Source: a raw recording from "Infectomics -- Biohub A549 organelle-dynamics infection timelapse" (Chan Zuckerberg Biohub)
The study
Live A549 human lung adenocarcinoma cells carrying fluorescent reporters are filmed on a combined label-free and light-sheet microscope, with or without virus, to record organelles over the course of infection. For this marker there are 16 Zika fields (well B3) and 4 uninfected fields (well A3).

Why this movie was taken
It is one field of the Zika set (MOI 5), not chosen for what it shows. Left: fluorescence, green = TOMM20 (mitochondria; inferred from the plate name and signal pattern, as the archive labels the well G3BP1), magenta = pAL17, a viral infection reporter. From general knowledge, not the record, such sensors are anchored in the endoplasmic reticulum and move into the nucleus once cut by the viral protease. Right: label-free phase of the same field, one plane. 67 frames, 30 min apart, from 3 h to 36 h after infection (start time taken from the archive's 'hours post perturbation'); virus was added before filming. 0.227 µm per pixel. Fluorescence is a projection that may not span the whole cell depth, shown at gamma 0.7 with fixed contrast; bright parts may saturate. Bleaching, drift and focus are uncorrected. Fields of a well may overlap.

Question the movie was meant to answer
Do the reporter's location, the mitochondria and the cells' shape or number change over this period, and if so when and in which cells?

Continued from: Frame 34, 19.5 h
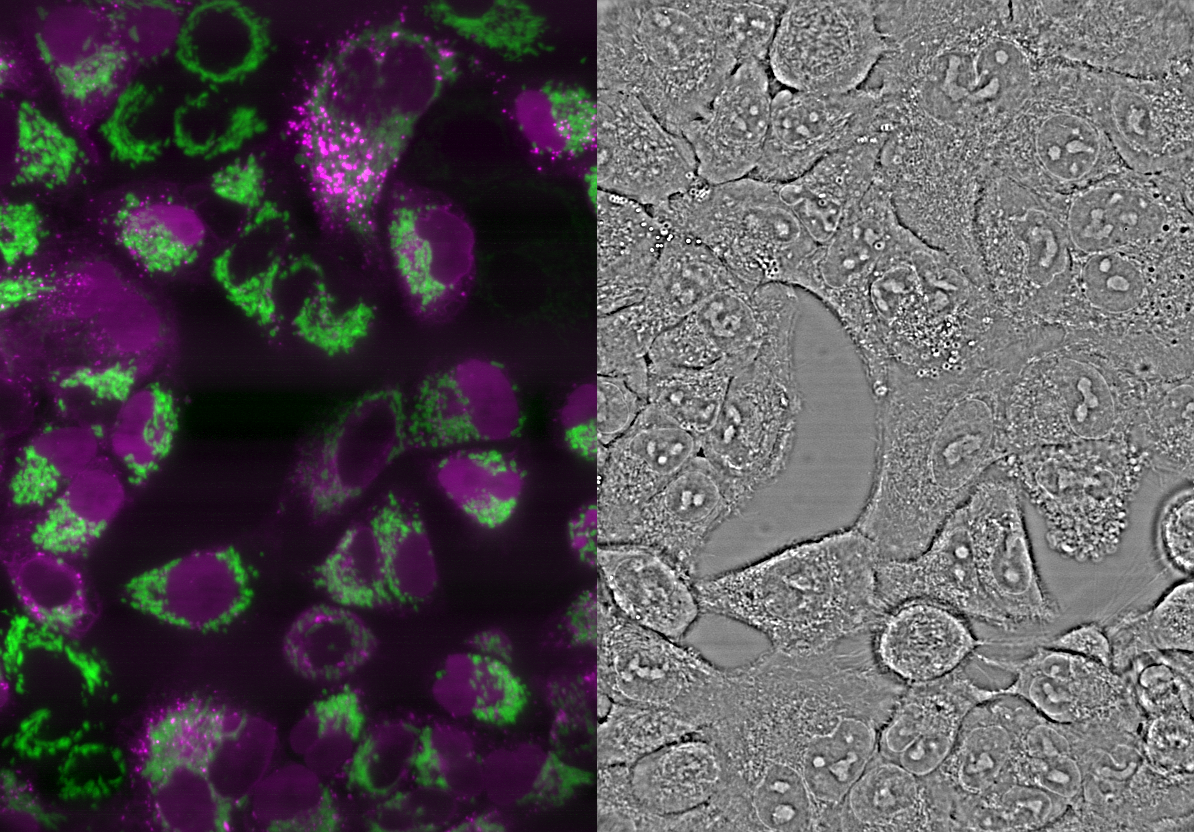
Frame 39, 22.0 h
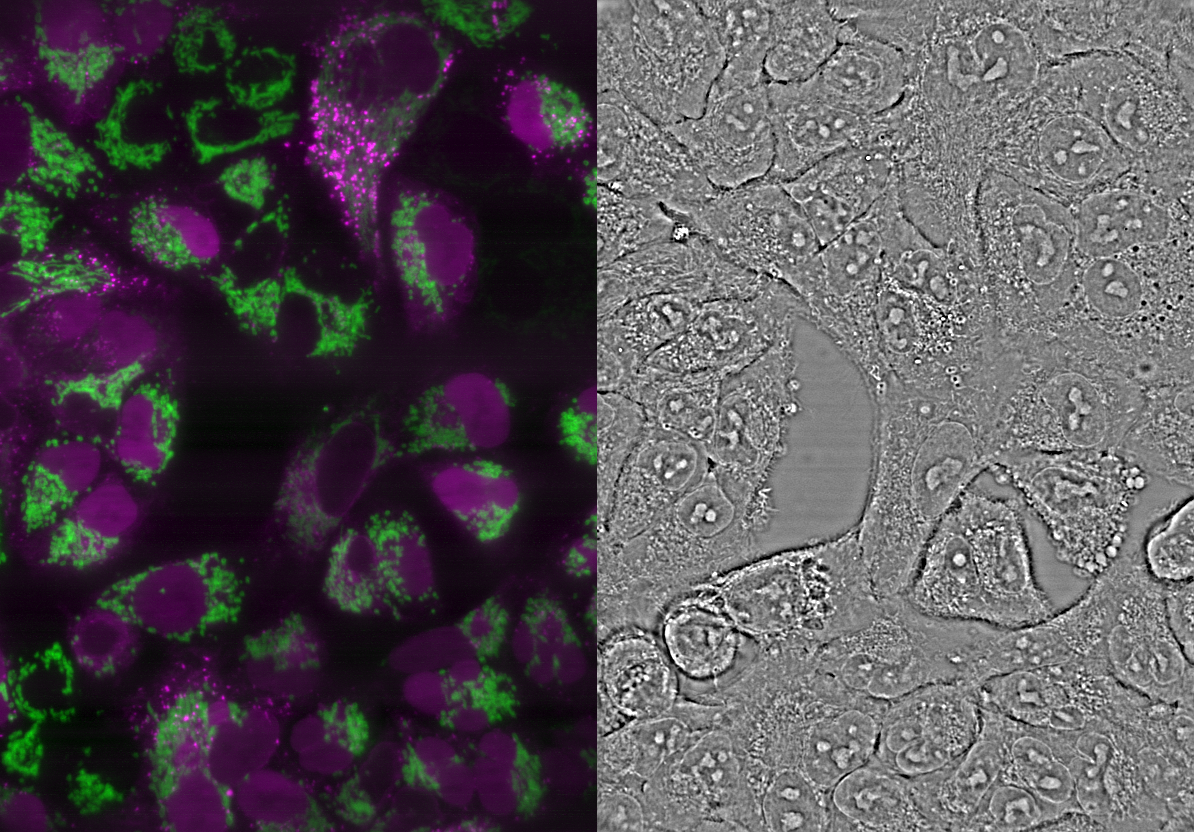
Division now gives a useful check on the nuclear pAL17. The filled-nucleus cell that rounded beneath the spindle cell's two-nucleus neighbour splits by 20.0 h and respreads by 20.5 h, and by 22.0 h at least its right-hand daughter has an evenly filled nucleus again. Reimport after the envelope reforms fits a soluble, cleaved reporter better than an ER-anchored one, though it does not identify the protease. Cluster and triangular-cell nuclei stay filled, and in the two-nucleus unit the right-hand nucleus now rises past its cytoplasm while the left stays dark. The spindle cell and the puncta-rich upper cell also stay dark, so the response remains uneven.

Proliferation continues: the upper-margin cell divides by 20.5 h, and a reporter-poor lower-left cell is round, with condensed chromosomes, by 22.0 h. Lamellae narrow the large gap and cover much of the right-hand one.

Other cells are contracting. The lower-left dark-nucleus cell rounds but keeps a nuclear void, arguing for loss of adhesion over mitosis. Vesicles line one end of its filled-nucleus neighbour, and the triangular cell narrows with larger marginal vesicles or blebs. The two-nucleus unit retracts as one body; a line has divided its nuclei since 3 h, so two tightly joined cells are likely. Viral stress is possible; no death is established.

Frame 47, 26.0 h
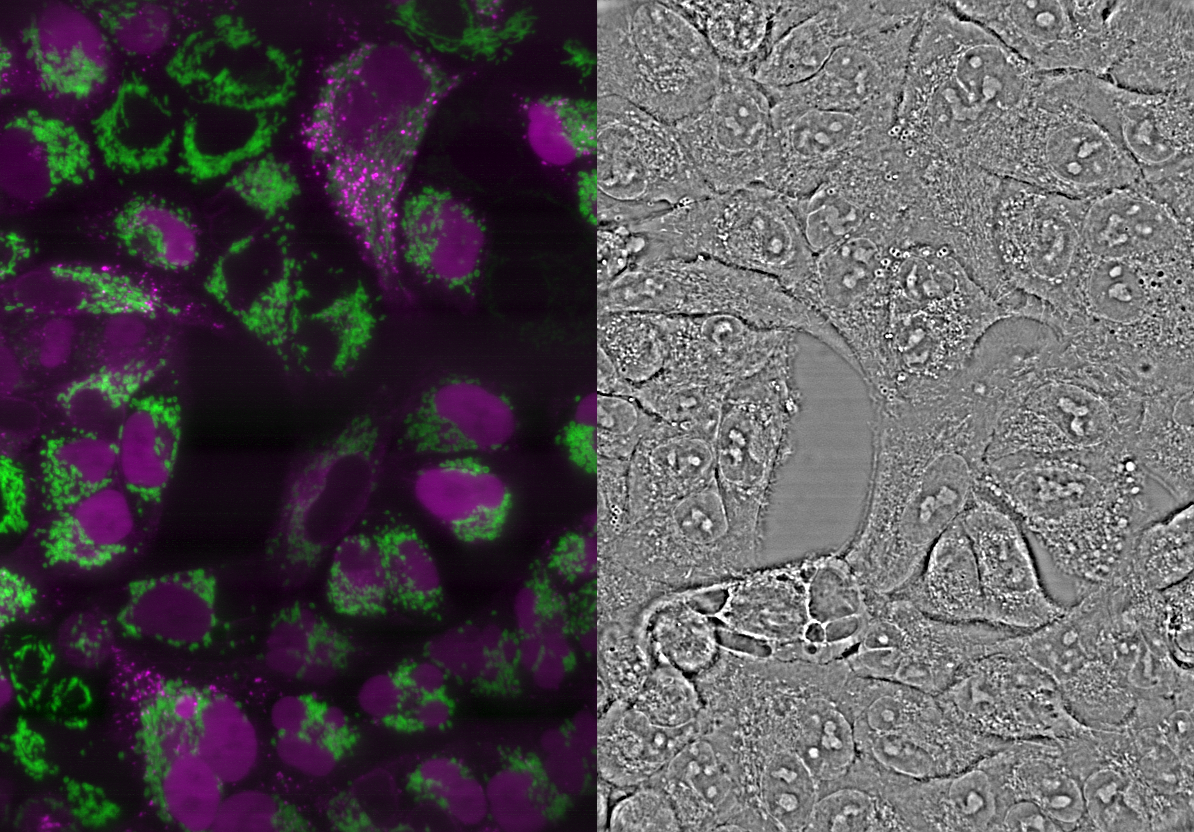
The filled-nucleus cell below the large gap is becoming vacuolated. The small vesicles at one end at 22.0 h are large, clear compartments by 24.0-24.5 h, and by 26.0 h they flank the cell body on both sides. Its TOMM20-marked mitochondria draw closer to a nucleus still full of pAL17. Zika drives swelling of ER-derived vacuoles in other cells; endosomal swelling, or spaces left between retracting processes, could look similar. It remains attached.

The two rounded lower-left cells part ways. The reporter-poor one holds a chromosome plate through 23-24 h and divides by 25.0 h, about 3 h after rounding, far slower than the earlier mitoses; its daughters stay small, their mitochondria ringing the nucleus. The dark-nucleus one stays round, loses its clear nuclear void and dims in pAL17, so it may be dying.

The triangular cell flattens with fewer vesicles. The two tightly joined cells below the spindle cell narrow until about 24.5 h, then broaden, and by 26.0 h both their nuclei hold pAL17.

pAL17 also strengthens in paired nuclei near the lower left, beside a small bright round body like a micronucleus, and perhaps in the puncta-rich upper cell. The spindle nucleus stays dark. Closure of the large gap has nearly stalled.

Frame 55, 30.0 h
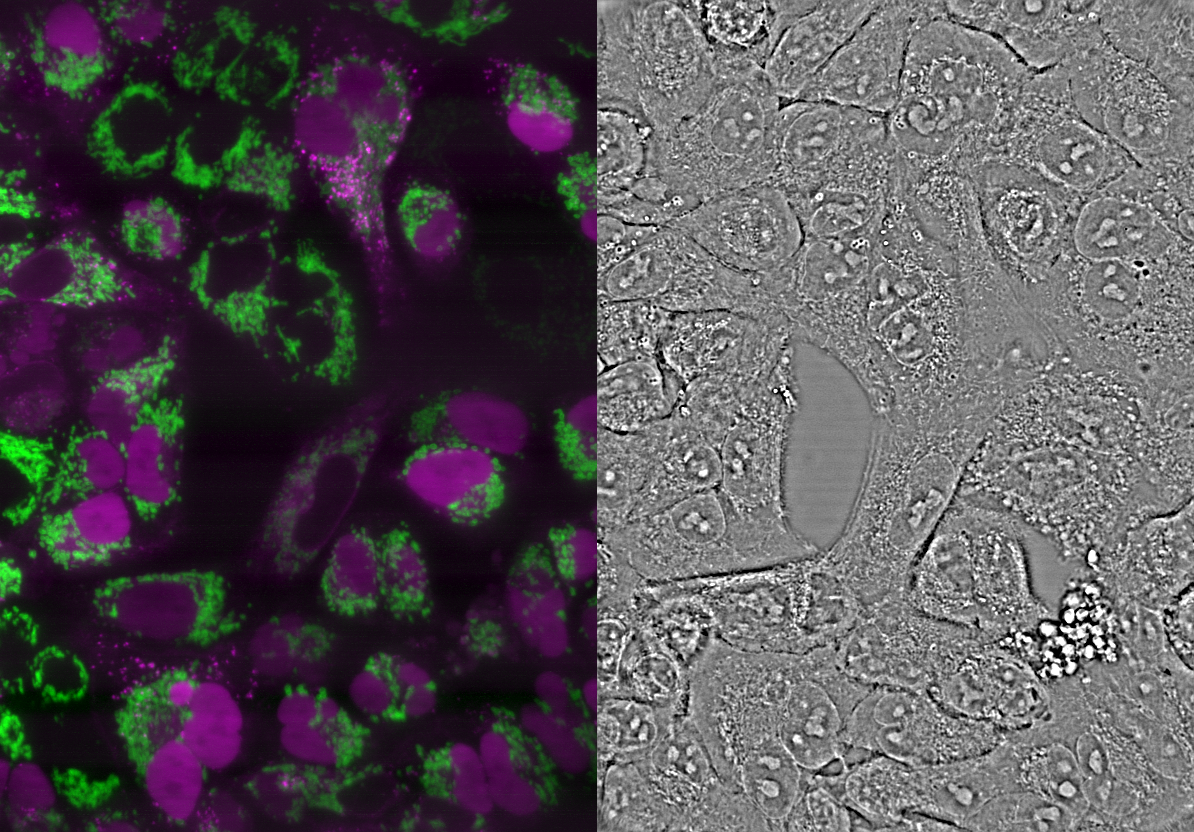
The first clear cell fragmentation now appears, while most cells stay attached. The right-hand daughter of the filled-nucleus cell that divided near 20 h is still flat at 29.0 h, and at 29.5 h a cluster of refractile bodies like apoptotic fragments replaces it beside the small right-hand hole, with a shrinking patch of TOMM20 inside. It therefore died in place and carried nuclear pAL17, though a cause other than Zika remains possible. The rounded dark-nucleus cell at the lower left has lost nearly all its pAL17 by about 29 h and may already be dead.

Cells still enter mitosis: a cell at the upper-left edge rounds by 29.0 h, its mitochondria scattered, and is still round at 30.0 h.

The cell with large clear compartments keeps them to 28.5 h, then flattens and loses them by 29.5-30 h, its mitochondria extending around the nucleus. Spaces between retracted processes fit this recovery better than vacuolation.

In the puncta-rich upper cell, pAL17 fills two nuclei or lobes above cytoplasmic level from about 27-28 h, suggesting delayed cleavage. The spindle nucleus stays dark. In the vesicle-filled, reporter-poor daughter, mitochondria shift into one outer arc around both nuclei, favouring a binucleate cell.

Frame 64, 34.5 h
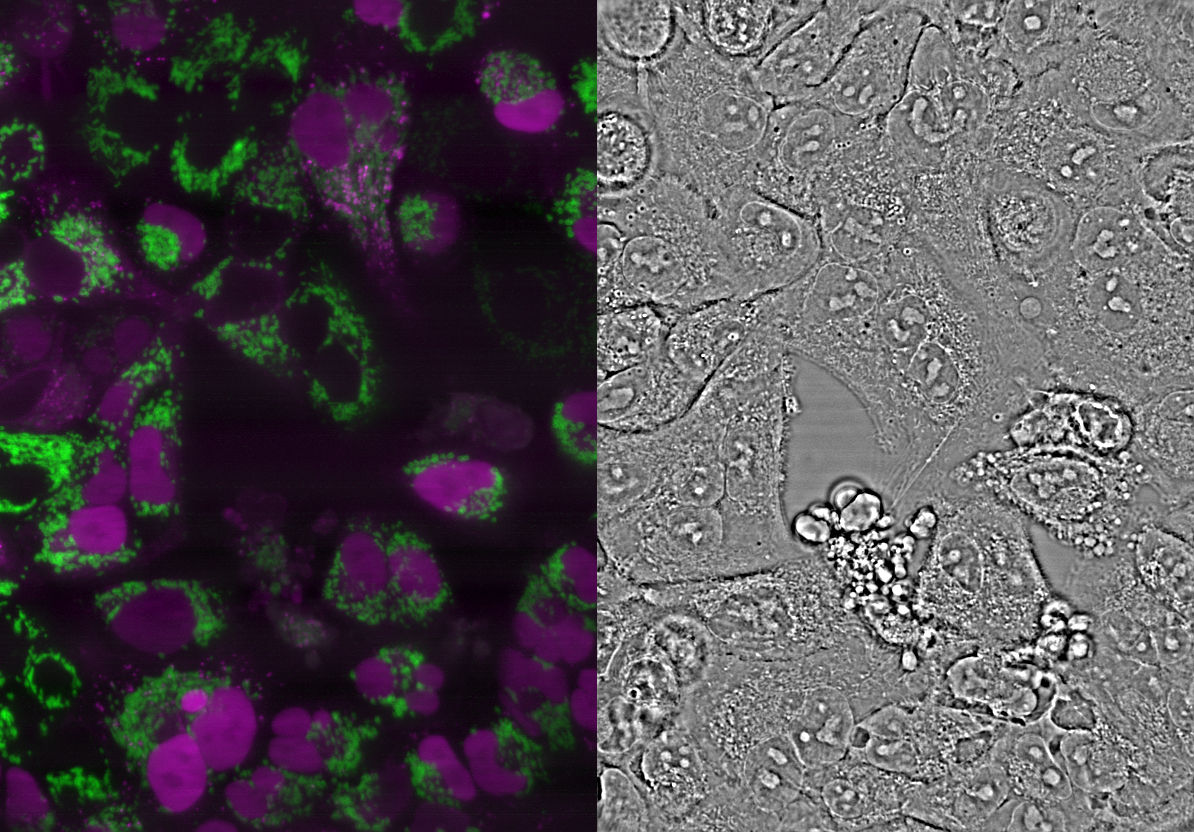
Cell death has spread and is again seen happening in place. The left-hand sister of the first dead cell is flat at 30.0 h and a mass of refractile, apoptotic-like bodies at 30.5 h, so both daughters of one filled-nucleus division die about 10 h after it. The spindle cell is intact with a dark nucleus at 33.5 h, but at 34.0 h it is gone and fragments mass near its former lower end. It died without detectable nuclear pAL17, so it could be a bystander or an infected cell that cleaved too little reporter.

The filled-nucleus cell above the triangular one contracts into a refractile body by 32.0 h, then its pAL17 and TOMM20 fade together by 34.0 h, probably because its membrane leaks or its proteins degrade. The triangular cell narrows with marginal vesicles or blebs but keeps its bright nucleus.

Mitosis now stalls. A filled-nucleus cell at the upper left rounds by 32.0 h, its pAL17 spreading through the cell, and is still round at 34.5 h, as is the edge cell that rounded at 29 h.

The upper-left cell whose nucleus has been filled since about 15 h gathers its mitochondria into a tight ball that indents the nucleus. In A549 cells Zika replication vesicles cluster on one side of the nucleus (PMC13288479), which could drive this, but they are not labelled here.

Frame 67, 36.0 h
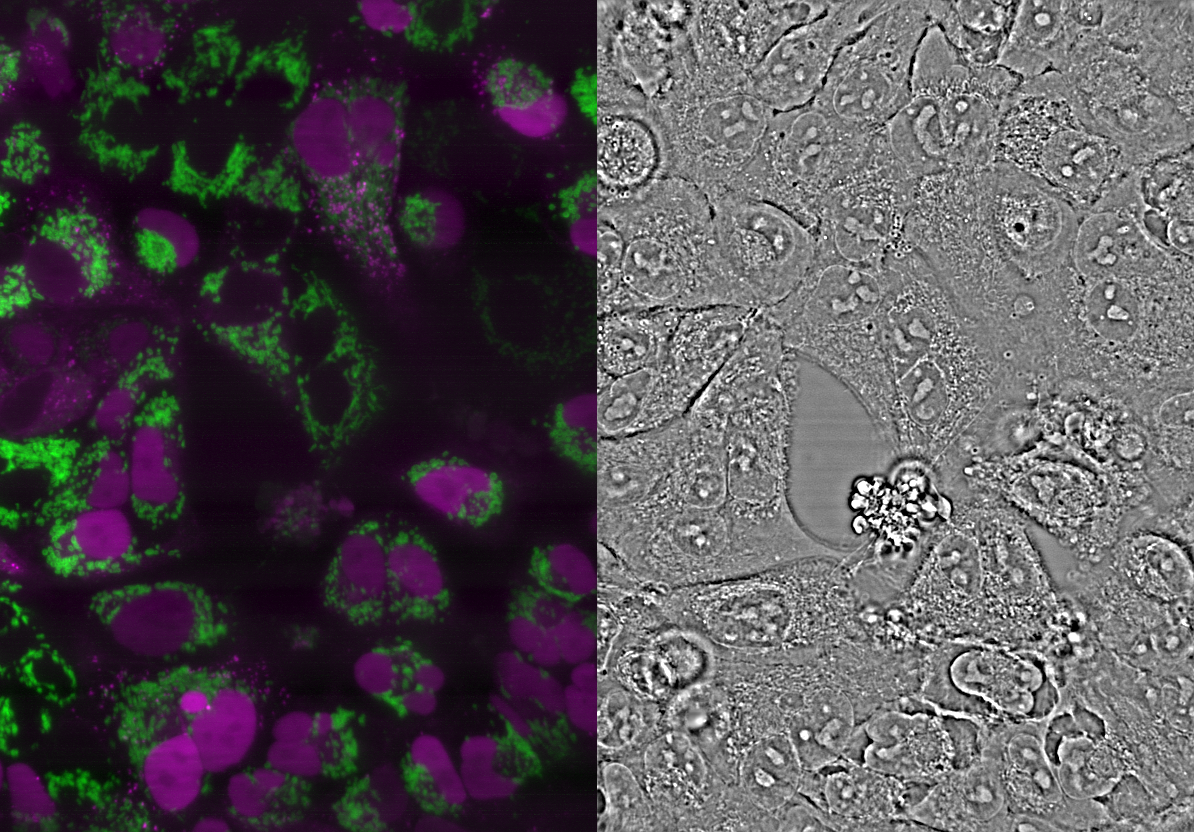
The earlier deaths are being completed while neighbouring cells pull apart. The spindle cell's loosely strewn fragments draw into one tight clump by 36.0 h, still holding faint pAL17 and TOMM20, probably as their last attachments give way. The cell above the triangular one loses nearly all its remaining fluorescence and its outline breaks up, strengthening the membrane-leak or protein-degradation reading. The sisters' fragments dwindle, perhaps detached or engulfed by neighbours. Around them, filled-nucleus cells with lobed nuclei draw in their margins, and the clear spaces between them widen, so contraction is still spreading.

The triangular cell flattens and sheds or resorbs many marginal vesicles while its nucleus stays full of pAL17, so nuclear reporter does not commit a cell to prompt death. The upper-left edge cell is still round after 7 h; its filled-nucleus neighbour, round for 4 h, blebs and elongates at 36.0 h, which could be late division or death. In the reporter-poor pair of nuclei, mitochondria extend as fine tubules.

Over the film, pAL17 filled nuclei unevenly from about 11-15 h in the earliest cells. Mitoses were brief at first but slow after about 22 h, and clear fragmentation began at 29.5 h. Mitochondria never collapsed uniformly.

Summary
PAL17 is presumably held in the ER until the Zika protease NS2B-NS3 cuts it, which lets the freed part enter the nucleus; a published sensor of this design responds to Zika protease in this way (PMC9640912). From 3 to about 10 h, pAL17 stayed mainly in the cytoplasm, puncta and nuclear envelopes. In the earliest cells nuclear pAL17 passed the cytoplasmic level between about 11 and 15 h, in others at 17-20 h, and in the latest at 25-28 h. By 36 h most reporter-bearing cells had filled nuclei.

The cells meanwhile kept migrating, closing gaps and dividing. Early mitoses took about an hour; one from 22 to 25 h took about 3 h, and two cells that rounded at 29 and 32 h were still round 7 and about 4 h later. Vesicle-rich, contracted states came and went, in one cell from the first frame.

Clear fragmentation began at 29.5 h. The first two cells to fragment were sisters from a filled-nucleus cell that divided near 20 h; a rounded lower-left cell had already lost its reporter. The spindle cell fragmented between 33.5 and 34 h. Most cells were still attached at 36 h.

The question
Yes for all three, unevenly. Reporter location changes: the share of the brightest diffuse reporter lying outside mitochondria-rich cytoplasm rises from about 0.24 at 13.5 h to 0.62 at 24 h and 0.86 at 36 h, while three uninfected fields stay level at about 0.2-0.3. Nuclear entry is therefore infection-linked, with onset near 11-15 h in the cluster, the cell above the gap and the top-right cell, 17.5 h in the triangular cell, and 27-28 h in the puncta-rich upper cell. Reporter-poor cells cannot be scored. Mitochondria show no uniform collapse, but TOMM20-marked pieces become modestly shorter, to about 70-75% of their starting length, without the same fall in two uninfected fields. Focus and signal loss may contribute, although fragmentation is reported in Zika-infected neural cells (PMC7785723). Rounding is mostly mitotic early, and later includes contraction, prolonged rounding and deaths. Cell number rises through division and then loses a few cells, but was not counted. In the uninfected fields compared, divisions of about an hour continue to the end, and no comparable run of fragmenting cells was seen. They share one well, so the deaths are probably but not firmly due to Zika.

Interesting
First, nuclear reporter did not predict who died. The spindle cell died with a dark nucleus and two sisters with filled ones, while the triangular cell survived with a filled nucleus for over 18 h. Bystander signalling, weak cleavage or unrelated death could explain the spindle cell. Staining for viral envelope protein and cleaved caspase-3 would separate these.

Second, a filled-nucleus cell divided at about 19.5-20 h, its daughters refilled, and both fragmented an hour apart at 29.5-30.5 h. Early protease activity may not block the cycle, and daughters may inherit virus and cleaved reporter together. Confidence is moderate, from one lineage; lineage tracking and an uncleavable reporter would test it.

Third, mitosis seems to slow late in infection, from about 1 h to 3 h and then to at least 4-7 h. Confidence is low to moderate, from three cells, one reporter-poor; timing mitoses across all fields with a chromosome marker and a protease inhibitor would test it.

